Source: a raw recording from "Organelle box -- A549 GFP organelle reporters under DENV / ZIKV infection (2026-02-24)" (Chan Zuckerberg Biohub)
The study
Live human lung adenocarcinoma A549 cells, each well carrying one GFP-tagged organelle marker, were imaged every 6 h under four conditions: two uninfected replicate wells, dengue virus and Zika virus. The collection allows organelles and cell form to be compared across conditions; with this marker there are 9 dengue, 9 Zika and 17 uninfected fields.

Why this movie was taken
It is one field of the dengue well C6, not chosen for what it shows. Left: GFP-tagged PEX3, a peroxisome marker, as a spinning-disk maximum projection that may not span the cells' whole depth. Right: label-free phase, one plane, reconstructed from brightfield. 0.352 µm per pixel. Four frames, at 0, 6, 12 and 18 h after the first; filming began a few hours after virus was added, dose not given. Nothing reports which cells are infected. Fluorescence is reduced in size, with gamma 0.7 and fixed contrast, and the brightest parts can saturate. Bleaching, drift and focus are uncorrected. Cells can move, divide or detach unseen between frames. Fields of one well may overlap and are not independent replicates.

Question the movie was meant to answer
Do the number, brightness or distribution of PEX3-labelled spots, or the cells' shape and density, change over 18 h in the dengue well, and does any change differ from the Zika and uninfected wells?

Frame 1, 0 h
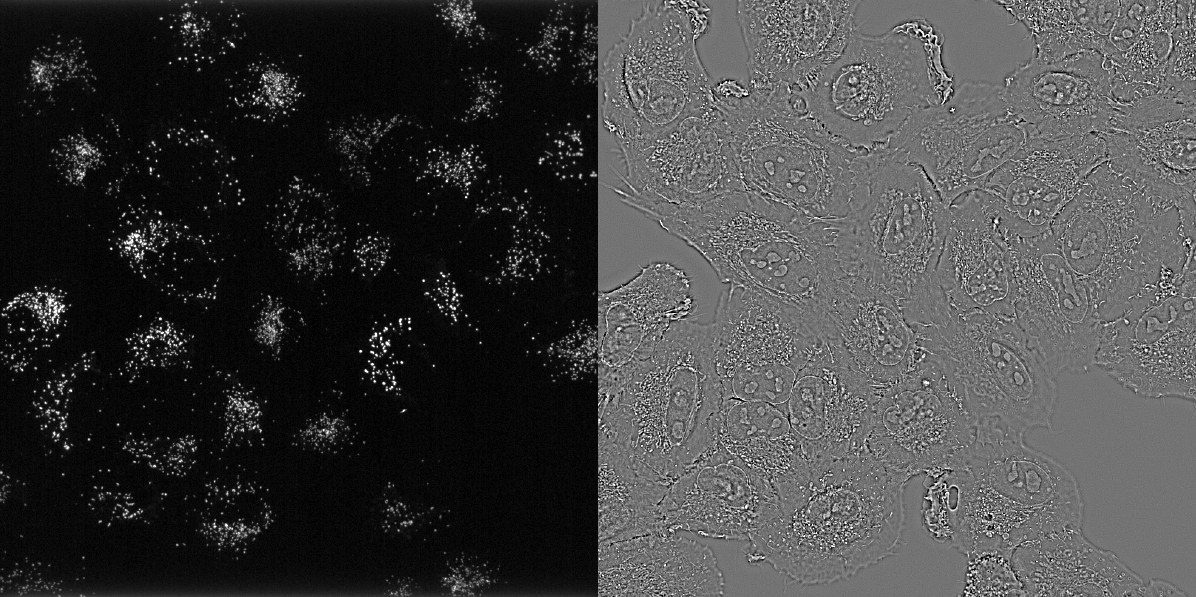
These A549 cells, a flat lung epithelial line, each carry many peroxisomes, small single-membrane organelles that oxidise fatty acids, help make ether lipids and break down hydrogen peroxide. PEX3 sits in the peroxisome membrane and docks PEX19, which delivers newly made membrane proteins, so each GFP spot reports one peroxisome or a tight group. Peroxisome number reflects growth and division, formation involving the ER, and removal by autophagy; in mammalian cells microtubules spread them through the cytoplasm. Peroxisomes also host MAVS antiviral signalling, and in other work dengue capsid binds PEX19 and peroxisomes are lost. The experiment asks whether anything similar follows here.

A few hours after virus addition, the cells form a spread, nearly continuous sheet with open gaps, intact nuclei with prominent nucleoli, and thin or ruffled free edges; there is no widespread rounding. PEX3 is mostly in discrete puncta with little diffuse signal, as expected if it is held in peroxisome membranes. Cells already differ: some pack many peroxisomes beside the nucleus, while others have sparse, larger-looking puncta ringing it. This probably reflects differences in tagged PEX3 level, cell shape or cell-cycle stage, and cannot identify infected cells. It is the baseline for later change.

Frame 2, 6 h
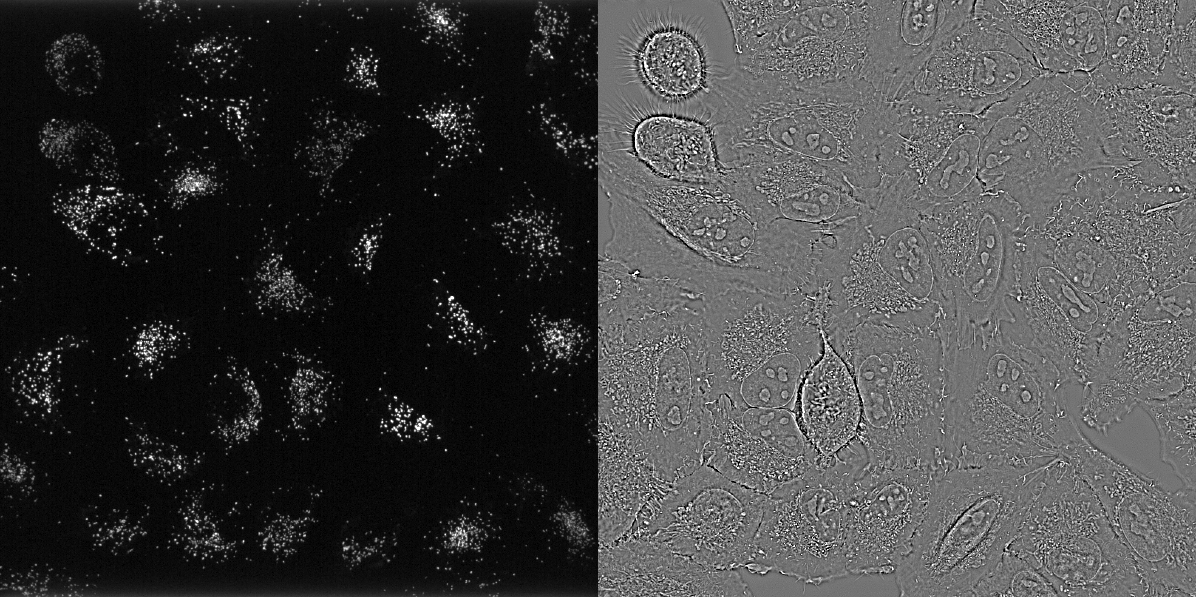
The A549 cells keep spreading, and their peroxisomes persist. Flat cytoplasm now fills most of the open space, which falls from roughly a tenth of the field to one or two per cent, with no general retreat. PEX3 remains in discrete puncta, still clustered in some cells and sparse in others, with no sheet-wide loss or diffuse signal. A few puncta look elongated or joined in rows, which could be growth before fission, tight groups or movement during the stack.

Three cells appear to be entering or passing through mitosis. Two neighbours near the upper left have rounded up, fringed with retraction fibres, the adhesive tethers left as a cell pulls in its edges; another in mid-sheet has contracted into a spindle. All three have lost the nuclear outline and nucleoli that their neighbours show, and instead hold a central group of short rods and grains, probably condensed chromosomes not yet in a tidy plate. PEX3 puncta are largely shut out of that zone, lying around it in the pair and as a one-sided crescent in the spindle. Puncta in the rounded pair are about a third dimmer than in the cells there at 0 h, perhaps because taller cells extend beyond the imaged depth, so this does not establish peroxisome loss. Chromatin is unlabelled, so mitosis remains an inference.

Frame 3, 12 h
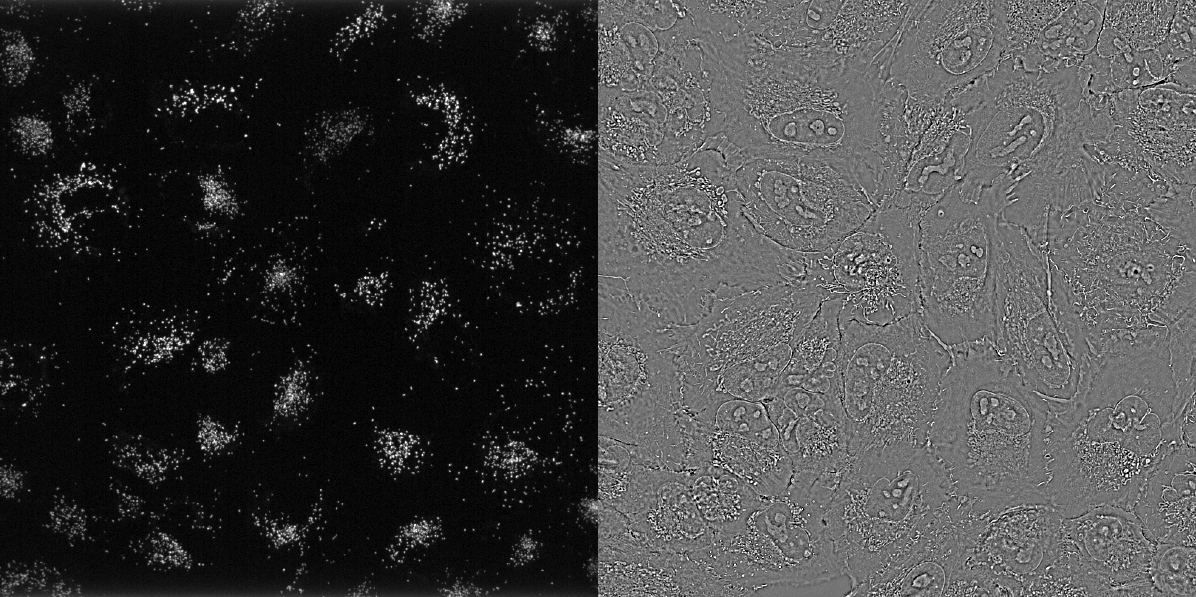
The A549 cells have closed all but a sliver of open space at the lower edge, and the rounding seen at 6 h has proved transient. Flat, compact cells with separate nuclei now occupy the place of the rounded pair, and where the spindle cell stood two small cells, their nuclei lobed, each hold a tight PEX3 cluster. Resolvable nuclei rise from about 31 to 36. Division, with peroxisomes shared between daughters, is the likeliest explanation, though 6 h gaps hide cytokinesis and cells may have migrated in. In other work, peroxisomes gather around the spindle poles in dividing HEK293 and HeLa cells and are shared evenly [PMC2633614]. Clear puncta in the new cells fit dimness from cell height better than peroxisome loss.

Across the sheet PEX3 remains punctate, with no general loss or diffuse signal. Some cells gather peroxisomes in a crescent beside the nucleus while others scatter them widely, probably through microtubule transport and cell spreading. One cell with coarse puncta, recognisable by its four-nucleolus nucleus, now shows finer, dimmer and more numerous ones: about 80 resolvable puncta against 55 at 6 h, with little change in its total signal. Fission or separation of clusters would fit, though focus could contribute. One mid-sheet cell looks contracted and full of short threads, with no sign of whether it is infected.

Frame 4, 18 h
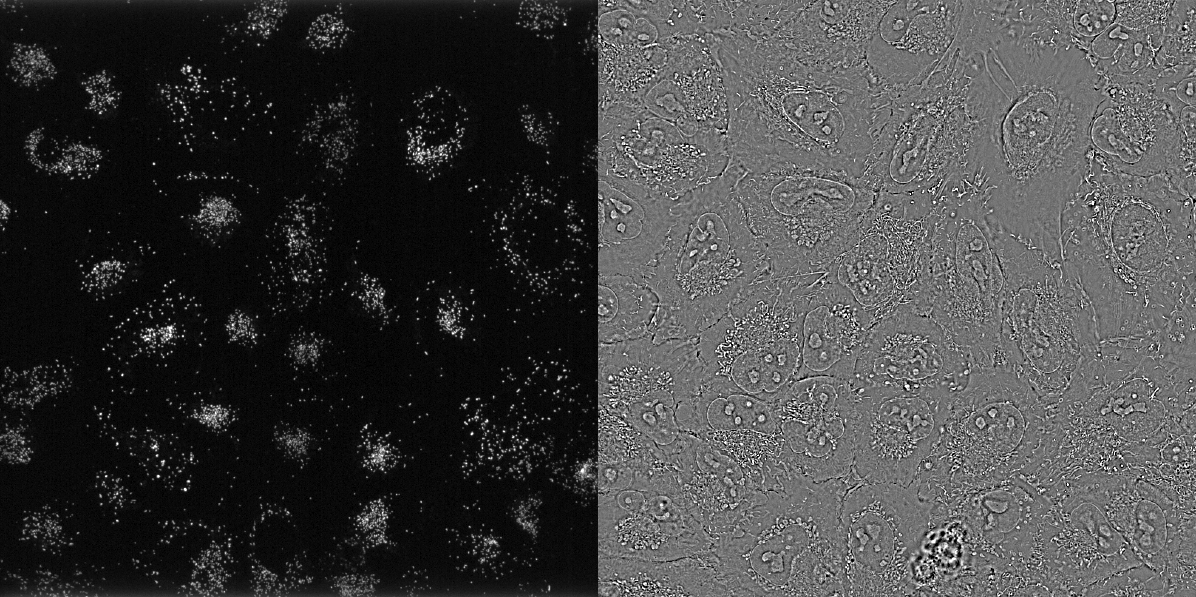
The A549 sheet is now closed and its peroxisomes persist, so by 18 h this dengue-well field shows no general PEX3 loss or diffuse signal; the brightest puncta are dimmer than at the start, but they dim similarly in uninfected fields. Peroxisome arrangement keeps changing: an upper-right cell's crescent now surrounds more of its nucleus, while compact clusters and scattered arrays coexist elsewhere, probably reflecting microtubule transport and changing cell shape. The contracted cell seen at 12 h appears to have re-spread: in its place a nucleus with the same several irregular nucleoli lies beside a broad field of threads, with its peroxisomes dispersed.

Two local changes stand out. Near the lower edge, a dense, blebbed body suggests a dying cell or its remains, with only faint PEX3; height or loss of the marker could explain that, and infection is unproven. At lower left, one cell, followed by its nucleus and neighbours, replaces fine, dense puncta with fewer, uneven ones, some large and bright. It resolves about 76 puncta instead of 91 but keeps roughly nine tenths of its signal, so clustering or enlargement fits better than wholesale loss. Neither change can be tied to dengue: uninfected fields also contain blebbed bodies and occasional cells with sparse, large bright puncta.

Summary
A549 cells keep peroxisomes for fatty-acid oxidation, ether-lipid synthesis and peroxide breakdown. PEX3 helps deliver membrane proteins to them, while growth, fission, autophagy and microtubule transport set their number and position. At 0 h, the cells formed a spread sheet with gaps over about a tenth of the field, and PEX3 marked discrete puncta, clustered in some cells and sparse in others. By 6 h, flat cytoplasm had filled most of the open space. Two cells had rounded up on retraction fibres and a third had become a spindle; all three lacked a nuclear outline and held central rods and grains that PEX3 puncta avoided, so they were probably in mitosis. By 12 h, only a sliver of open space remained and small, compact cells occupied these places, probably daughters, though migration is possible. At 18 h, the sheet was closed, peroxisomes were still punctate, arranged in rings, compact clusters or wide scatters, and one dense, blebbed body suggested a dying cell or its remains. The field therefore shows sheet closure, probable division and peroxisome rearrangement, without visible general peroxisome loss.

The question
The movie answers partly. PEX3 stays in puncta throughout, with no shift to diffuse signal. Resolvable puncta rise by roughly 10–20% over 18 h and total signal falls only about 4%, while resolvable nuclei rise from about 30 to 37, so a modest fall per cell is not excluded. The brightest puncta dim by about a quarter. Distribution and shape change locally: probable mitotic rounding at 6 h, clusters that spread or tighten, and a blebbed body at 18 h. Compared with two uninfected fields and one Zika field, nothing here is clearly specific to dengue. Gaps close and puncta stay discrete in all of them; puncta rise by about 34–58% in the uninfected fields and 25% in the Zika field by the same count that gives 8% here, but those fields began with more open space. Two further dengue fields gave about 11% and 30%. The bright-end dimming also occurs in both uninfected fields, though not in the Zika field. Infected cells are unmarked, the fields of a well are not independent, and few were compared, so a subtle dengue effect remains open.

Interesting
1. Three cells at 6 h had no visible nucleus and a central group of rods ringed or flanked by PEX3; compact cells with clear puncta occupied their places at 12 h. Peroxisomes were probably partitioned at mitosis, with the dimness of the rounded pair caused by cell height. Fairly confident of mitosis; test with full-depth imaging every 5–10 minutes and a chromatin marker.

2. An upper-right cell's PEX3 crescent at 12 h became nearly a ring around its nucleus at 18 h, while a lower-right cluster became more widely scattered. Motors or cell spreading could reposition peroxisomes without changing their number. The rearrangement is fairly clear if these are the same cells, but its cause is a guess; test with tracking, a tubulin marker and brief nocodazole treatment.

3. Two cells changed punctum size in opposite directions. A cell with four nucleoli went from about 55 coarse puncta at 0 and 6 h to about 80 finer ones at 12 h with similar total signal, which fits fission or separation of clusters; a lower-left cell went from fine puncta at 12 h to fewer, uneven, sometimes large ones at 18 h. The changes are fairly clear, their causes are not; test with rapid tracking, super-resolution imaging, endogenous PEX14 staining and DRP1 or PEX11β knockdown.

